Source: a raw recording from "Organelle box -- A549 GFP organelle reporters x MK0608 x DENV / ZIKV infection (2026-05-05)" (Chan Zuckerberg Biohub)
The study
Live A549 human lung adenocarcinoma cells, each well with one GFP organelle marker and one mCherry virus reporter, were imaged in 3D with no infection or with dengue or Zika virus, and with the antiviral MK-0608 or its solvent DMSO.

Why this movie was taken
It is one field of many in a systematic collection, not chosen for what it shows. It is from well G4: Zika virus plus DMSO (vehicle), no antiviral. Same-marker movies cover uninfected cells with DMSO or 30 uM MK-0608. Top left: GFP-G3BP1, a marker for stress granules (maximum projection, perhaps not the full cell depth). Top right: label-free phase, one plane. Bottom left: mCherry pAL17, the ZIKV translocation sensor; from general knowledge, not the record, such sensors are anchored in the endoplasmic reticulum and enter the nucleus once cut by the viral protease. Bottom right: merge, GFP green, mCherry magenta. Spinning-disk confocal, 0.353 µm per pixel. Only 4 frames, 0, 6, 12 and 18 h after the first; filming began a few hours after virus was added, dose not given. Cells can move, divide or detach unseen between frames. Gamma 0.7, fixed contrast; bright parts may saturate. No bleaching, drift or focus correction.

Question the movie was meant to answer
Do the distributions of G3BP1 and the virus sensor, and the cells' appearance, change over 18 h in the Zika-infected well, and if so when and in which cells?

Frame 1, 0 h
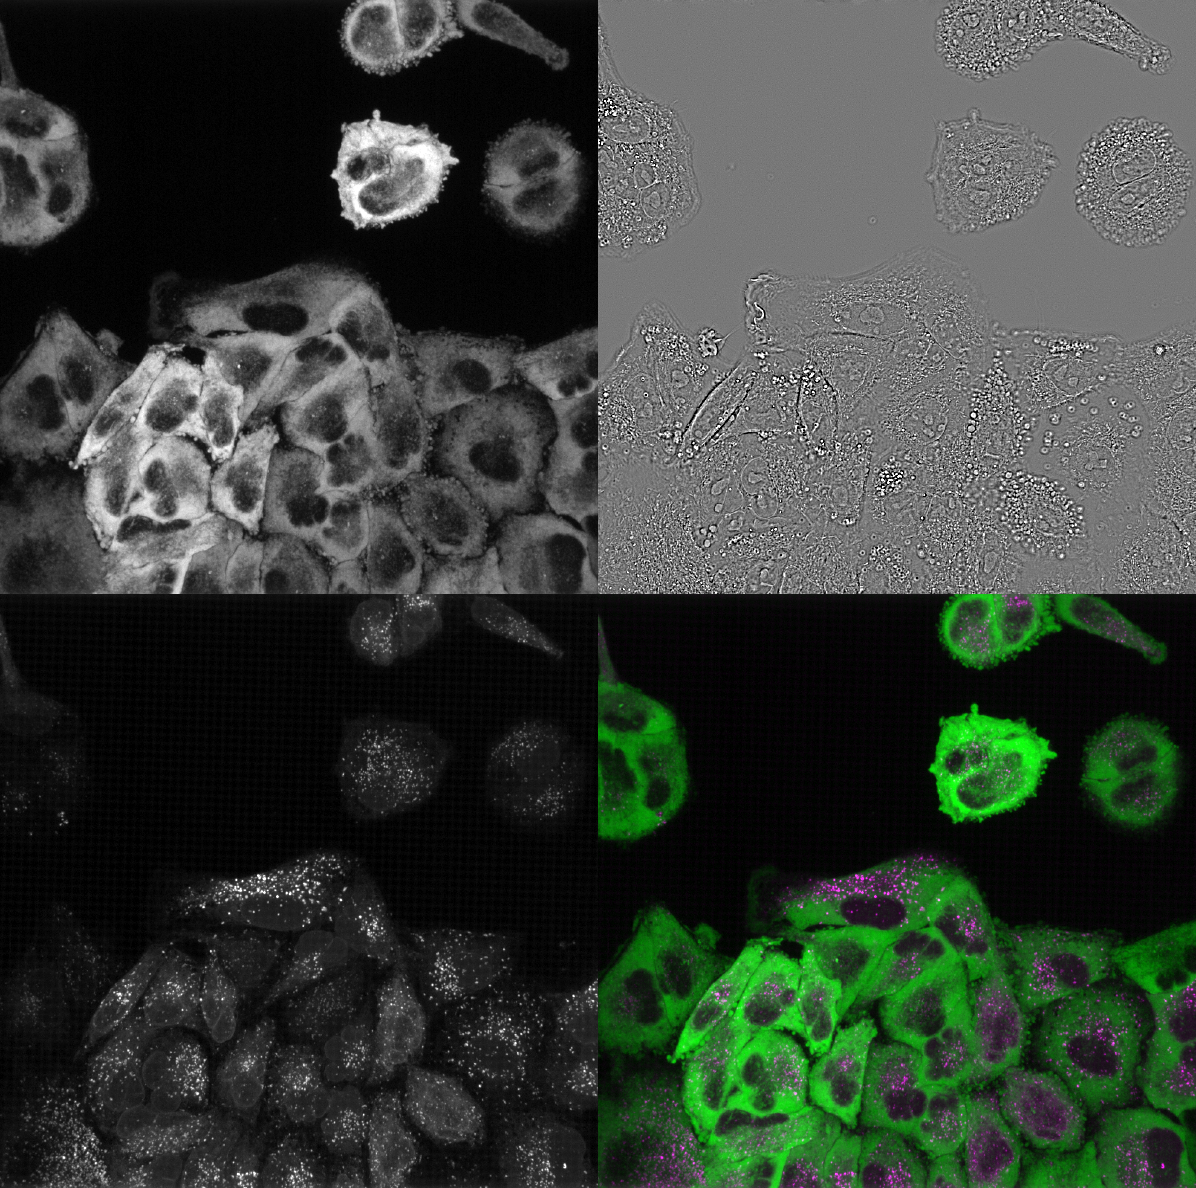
These A549 lung epithelial cells carry two readouts of Zika infection. G3BP1 is an RNA-binding protein that is normally spread through the cytosol. When stress stalls translation, for example after PKR senses viral double-stranded RNA, it condenses with untranslated mRNA into stress granules. In other work Zika inhibits these granules to varying degrees (PMC6613768), so their absence would not rule out infection. Zika translates its genome at the ER, and its NS2B-NS3 protease should cut the ER-anchored sensor, releasing mCherry into the nucleus. The movie asks which cells do either, and when.

At this first time point the cells show no clear stress response. G3BP1 fills the cytoplasm smoothly and is low in the nuclei, with only a few tiny specks, while its level varies strongly between cells, probably reflecting reporter expression. The sensor lies in bright cytoplasmic puncta over a faint haze, and in several cells it also draws a thin rim around the nucleus. Haze and rim fit uncut sensor in the ER and the continuous nuclear envelope; the puncta may be aggregates or lysosomal material. No nucleus is distinctly filled, although a few cells at the right of the island have a haze that overlaps the nuclear area, which a projection cannot resolve. Most cells are spread in a cohesive island, with some isolated neighbours. Several have lobed or multiple nuclei, and many have vesicle-rich cytoplasm or knobbly, bleb-like edges; uninfected cells look just as uneven, so these traits are not signs of infection.

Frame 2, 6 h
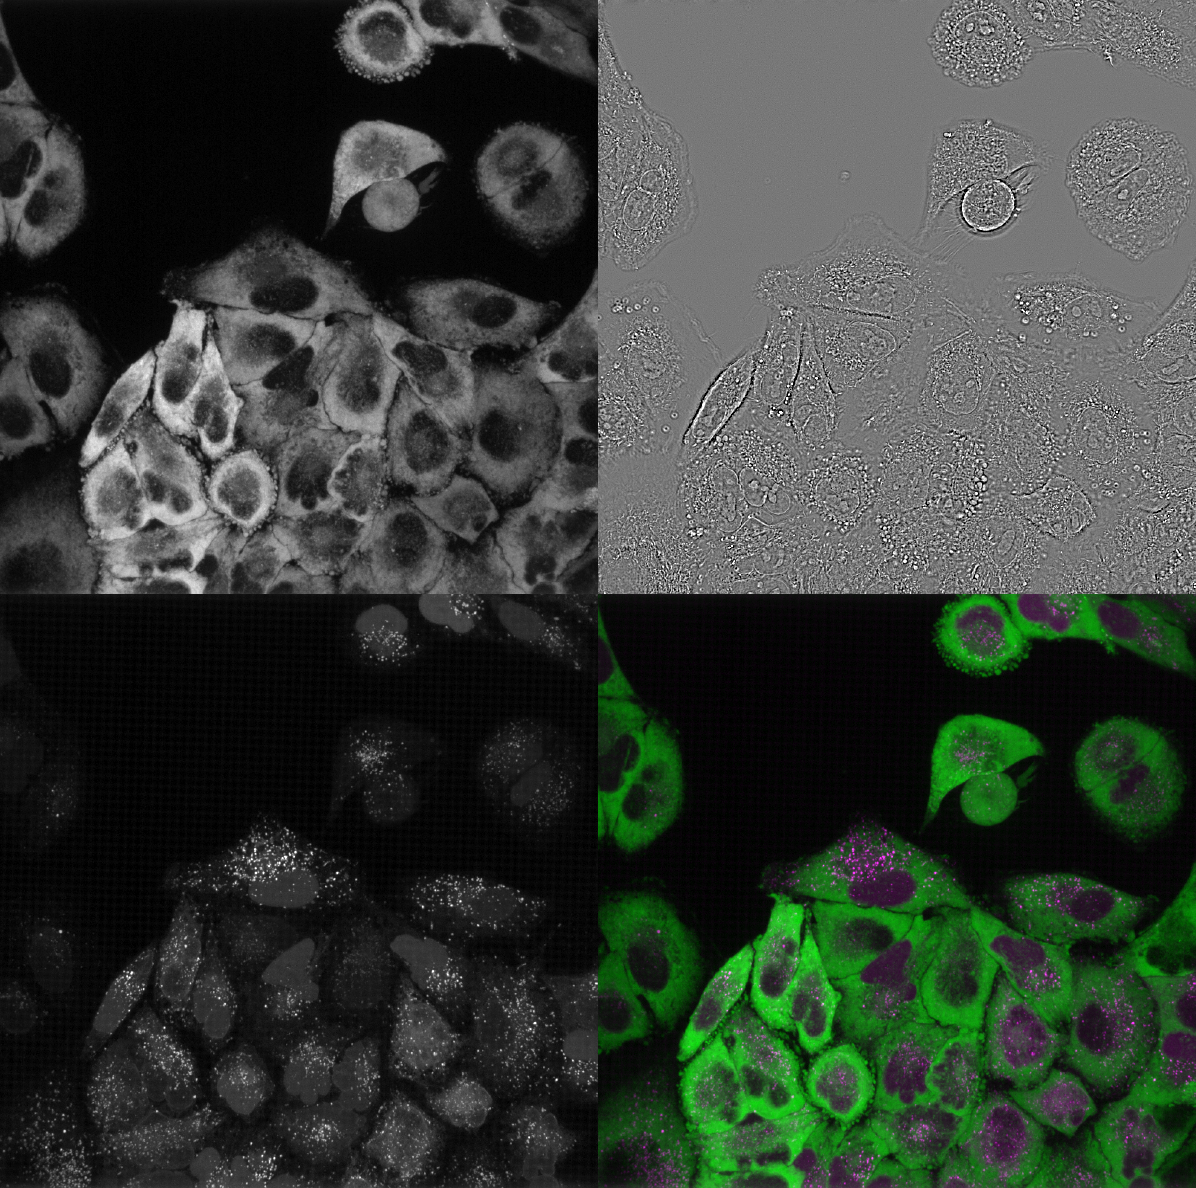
Zika protease has probably become active in a subset of these cells, because the sensor now fills nuclei it did not distinctly fill at 0 h. The clearest are the spread cell at the island's top margin, a cell with an irregular nucleus just below it, another near the upper right of the island, and cells at the top edge of the field. There the sensor evenly fills the nuclear area that G3BP1 leaves dark. If cleavage caused this, these cells have already translated viral polyprotein. Others remain punctate or too dim to call, perhaps reflecting uneven viral entry, replication or sensor expression. The cytoplasmic puncta persist, so they are probably not the main pool being released.

G3BP1 stays diffuse, without clear stress granules, so any viral translation is not accompanied by visible condensation at this time point. One isolated cell has rounded up on retraction fibres with G3BP1 throughout, probably in mitosis, although early detachment or death is possible.

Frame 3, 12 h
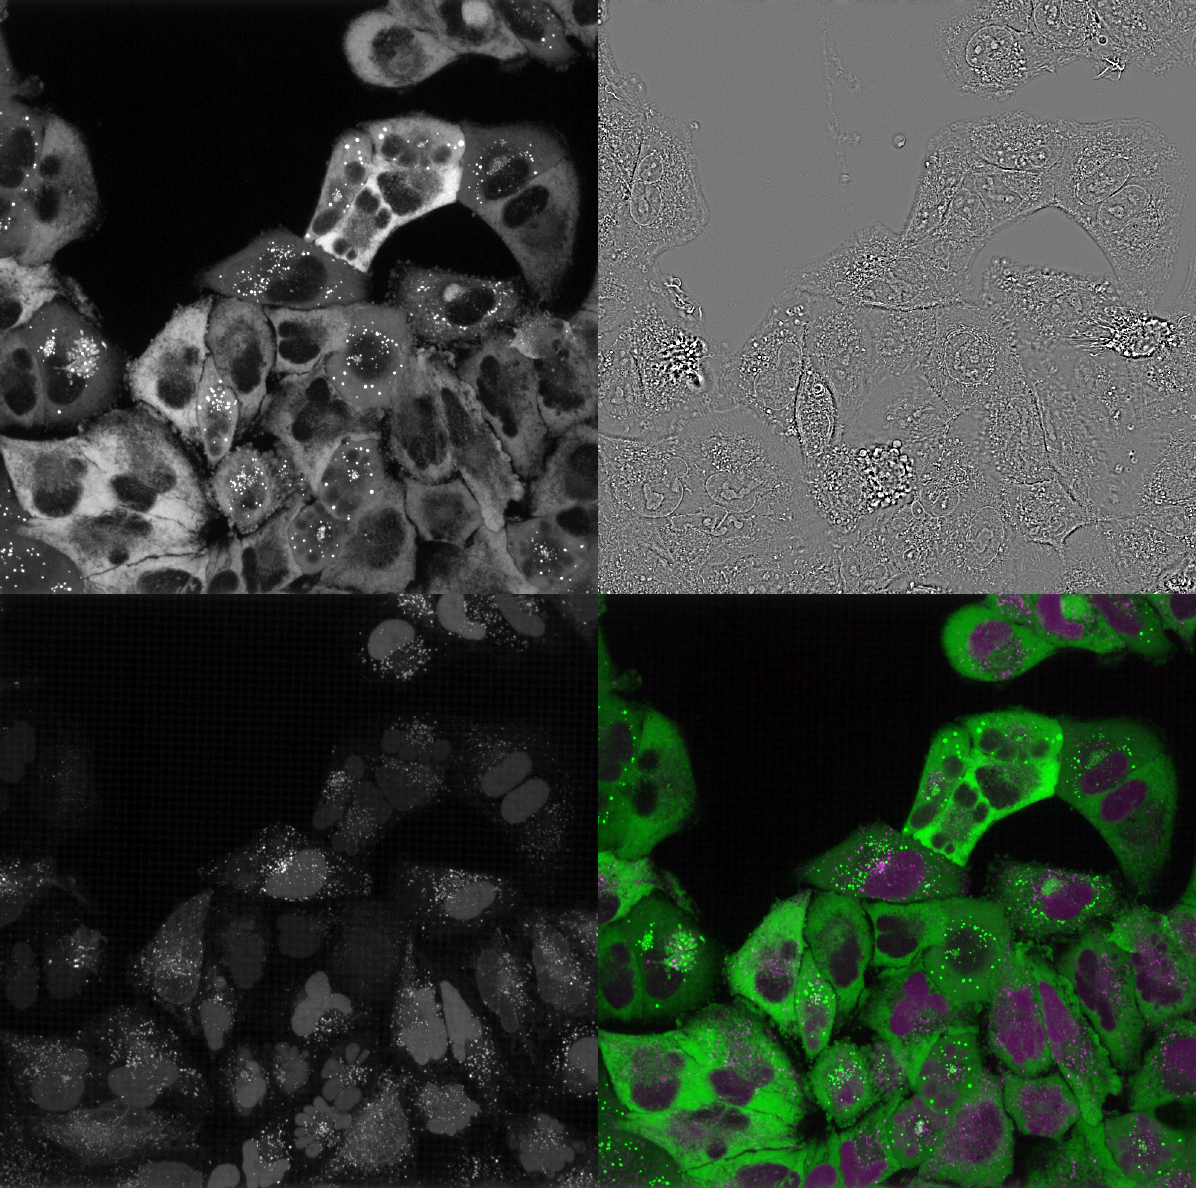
A subset of these cells has now mounted a stress response: G3BP1 has condensed into bright cytoplasmic foci, roughly five times as many distinct ones as at 6 h. They are probably stress granules formed as translation stalls, perhaps through PKR; in other A549 work Zika raises PKR-dependent eIF2α phosphorylation only after 12 h of infection (PMC10653888). Small round foci could instead be RNase L-dependent bodies, which also contain G3BP1 in A549 cells (PMC7008361). The spread cell at the island's top margin had a sensor-filled nucleus at 6 h without granules and now has both, so there sensor release preceded condensation. Its diffuse G3BP1 has dimmed by about a third while its total is little changed, consistent with recruitment into granules. The cell below the arch-shaped gap and one at the top edge also hold a smooth, rounded G3BP1 mass beside the nucleus, possibly near viral replication sites. The dense cluster in a cell at the left margin is less certain, because a refractile, sensor-bearing clump lies over it.

More nuclei now contain sensor, about 40% distinctly, but the responses do not match cell for cell: the cell with a lobed, sensor-filled nucleus mid-island lacks granules, while a granule-ringed neighbour has little nuclear sensor. Zika suppression, timing or sensor expression could explain this.

A few cells have become heavily blebbed, refractile clumps, suggesting death. The rounded cell is gone; multinucleate cells at its former site fit abnormal division, but lineage is untraceable.

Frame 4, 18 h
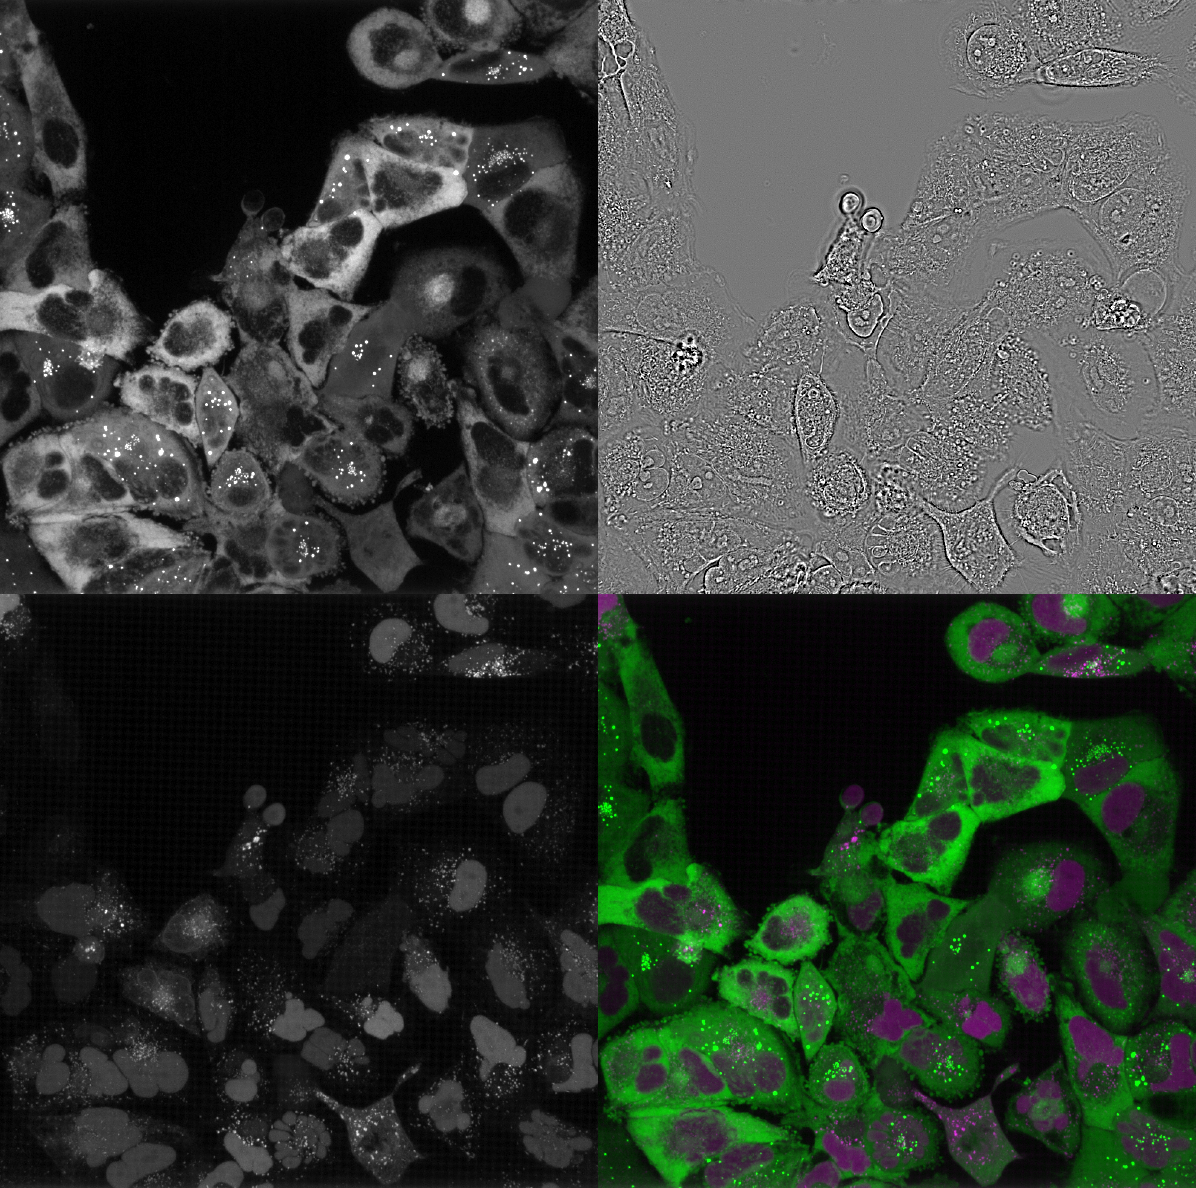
The infection response has diverged: some cells keep or form G3BP1 foci while others lose them, so the field's total is little changed. Among the large multinucleate cells at lower left, smooth at 12 h, one now holds many bright foci and its lower neighbours a few, while another stays smooth; their nuclei are now clearly sensor-filled, including one cell whose nucleus had been only rimmed. Condensation and sensor release are thus both still beginning in new cells. Below the arch-shaped gap, what is probably the same cell has lost nearly all its scattered foci but keeps an enlarged juxtanuclear G3BP1 mass and a sensor-filled nucleus. The foci may have dissolved as translation recovered or through viral suppression. Similar masses are now clear in several other cells, including two at the top edge, most with sensor-filled nuclei and few or no foci, so this is probably a separate, spreading structure. In other work Zika gathers ER into perinuclear replication compartments (PMC10754076), which might underlie it. The lobed-nucleus cell mid-island still lacks granules.

Near the former top-margin cell lies a shrunken cell with two large blebs and few foci, probably that cell dying, though identity is uncertain. A sharply angular cell at the lower edge has contracted; G3BP1 shows no nucleus, but the sensor dips near its centre and does not fill a nucleus. Cytoplasm overlying an intact nucleus in a thickened cell could explain this as well as nuclear-barrier failure. Gaps have opened among rounder, knobbly-edged cells, but the area covered by cells has not fallen, so retraction and movement matter at least as much as loss.

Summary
Zika translates its polyprotein at the ER, where viral protease should cut the sensor and release mCherry into nuclei. G3BP1 reports a second process: it condenses with untranslated mRNA when stress stalls translation. At 0 h G3BP1 was smooth apart from tiny specks, and the sensor lay in cytoplasmic puncta, haze and thin nuclear rims, with no distinctly filled nucleus. By 6 h several nuclei had filled with sensor, including that of the spread cell at the island's top margin, while G3BP1 stayed diffuse. By 12 h about 40% of nuclei were distinctly filled, and a subset of cells held G3BP1 foci, probably stress granules, or a rounded juxtanuclear mass; a few blebbed, refractile clumps suggested death. By 18 h the responses had diverged: lower-left multinucleate cells had gained foci, the cell below the arch-shaped gap had probably lost nearly all of its scattered foci, juxtanuclear masses were clear in more cells, and other cells never visibly formed foci. Gaps opened in the island and some cells were shrunken or angular, though the cell-covered area did not fall. Across the field sensor release began before condensation, but neither predicted the other cell by cell.

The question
Largely answered. All three readouts change. The sensor enters nuclei in a subset by 6 h and in many cells by 12 and 18 h (compare 0 with 6 h). G3BP1 foci appear between 6 and 12 h in scattered cells, and by 18 h in others; in two other fields of this well a few cells already have foci at 6 h. Three uninfected fields, two with DMSO and one with MK-0608, show no comparable nuclear filling or rise in foci over 18 h, so both changes go with infection. Appearance is less specific: knobbly edges, vesicles, lobed nuclei and occasional blebbed clumps also occur without virus. The uninfected DMSO fields filled in more, from about 60% to 74 and 91% covered, against 58 to 69% here, but a few fields cannot establish a growth difference. No infected, drug-treated movie and no stain for virus was available, so dependence on replication is untested. Six-hour gaps also hide exact onset, brief granules and some cell identities.

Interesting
First, G3BP1 forms two kinds of structure. Below the arch-shaped gap, a juxtanuclear mass persists from 12 to 18 h while scattered foci vanish, and similar masses appear in several other cells by 18 h. It might be G3BP1 held near replication sites, or an aggregate. Published work disagrees: G3BP1 overlapped Zika dsRNA in Huh7 cells (PMC6613768) but was not enriched in replication organelles in A549 cells (PMC10830107). Staining for dsRNA, NS3 and eIF3 would test it. The scattered foci could be stress granules or RNase L-dependent bodies (PMC7008361); an RNase L knockout would separate these.

Second, some sensor-filled cells, such as the lobed-nucleus cell, show no granules at any sampled time. They may suppress condensation or have escaped sensing; only about 10% of Zika-infected A549 cells held granules at 24 h in one study (PMC10830107). The pattern is clear, the cause is not. Faster imaging, phospho-eIF2α staining and PKR knockout would help.

Third, many nuclei of unequal size appear where a rounded cell sat at 6 h, which could mean failed division. Lobed and multiple nuclei exist from 0 h and are also common in uninfected fields, so the cell line or reporter is a likelier source than the virus. Histone-labelled lineage tracking in infected and uninfected wells would test it.

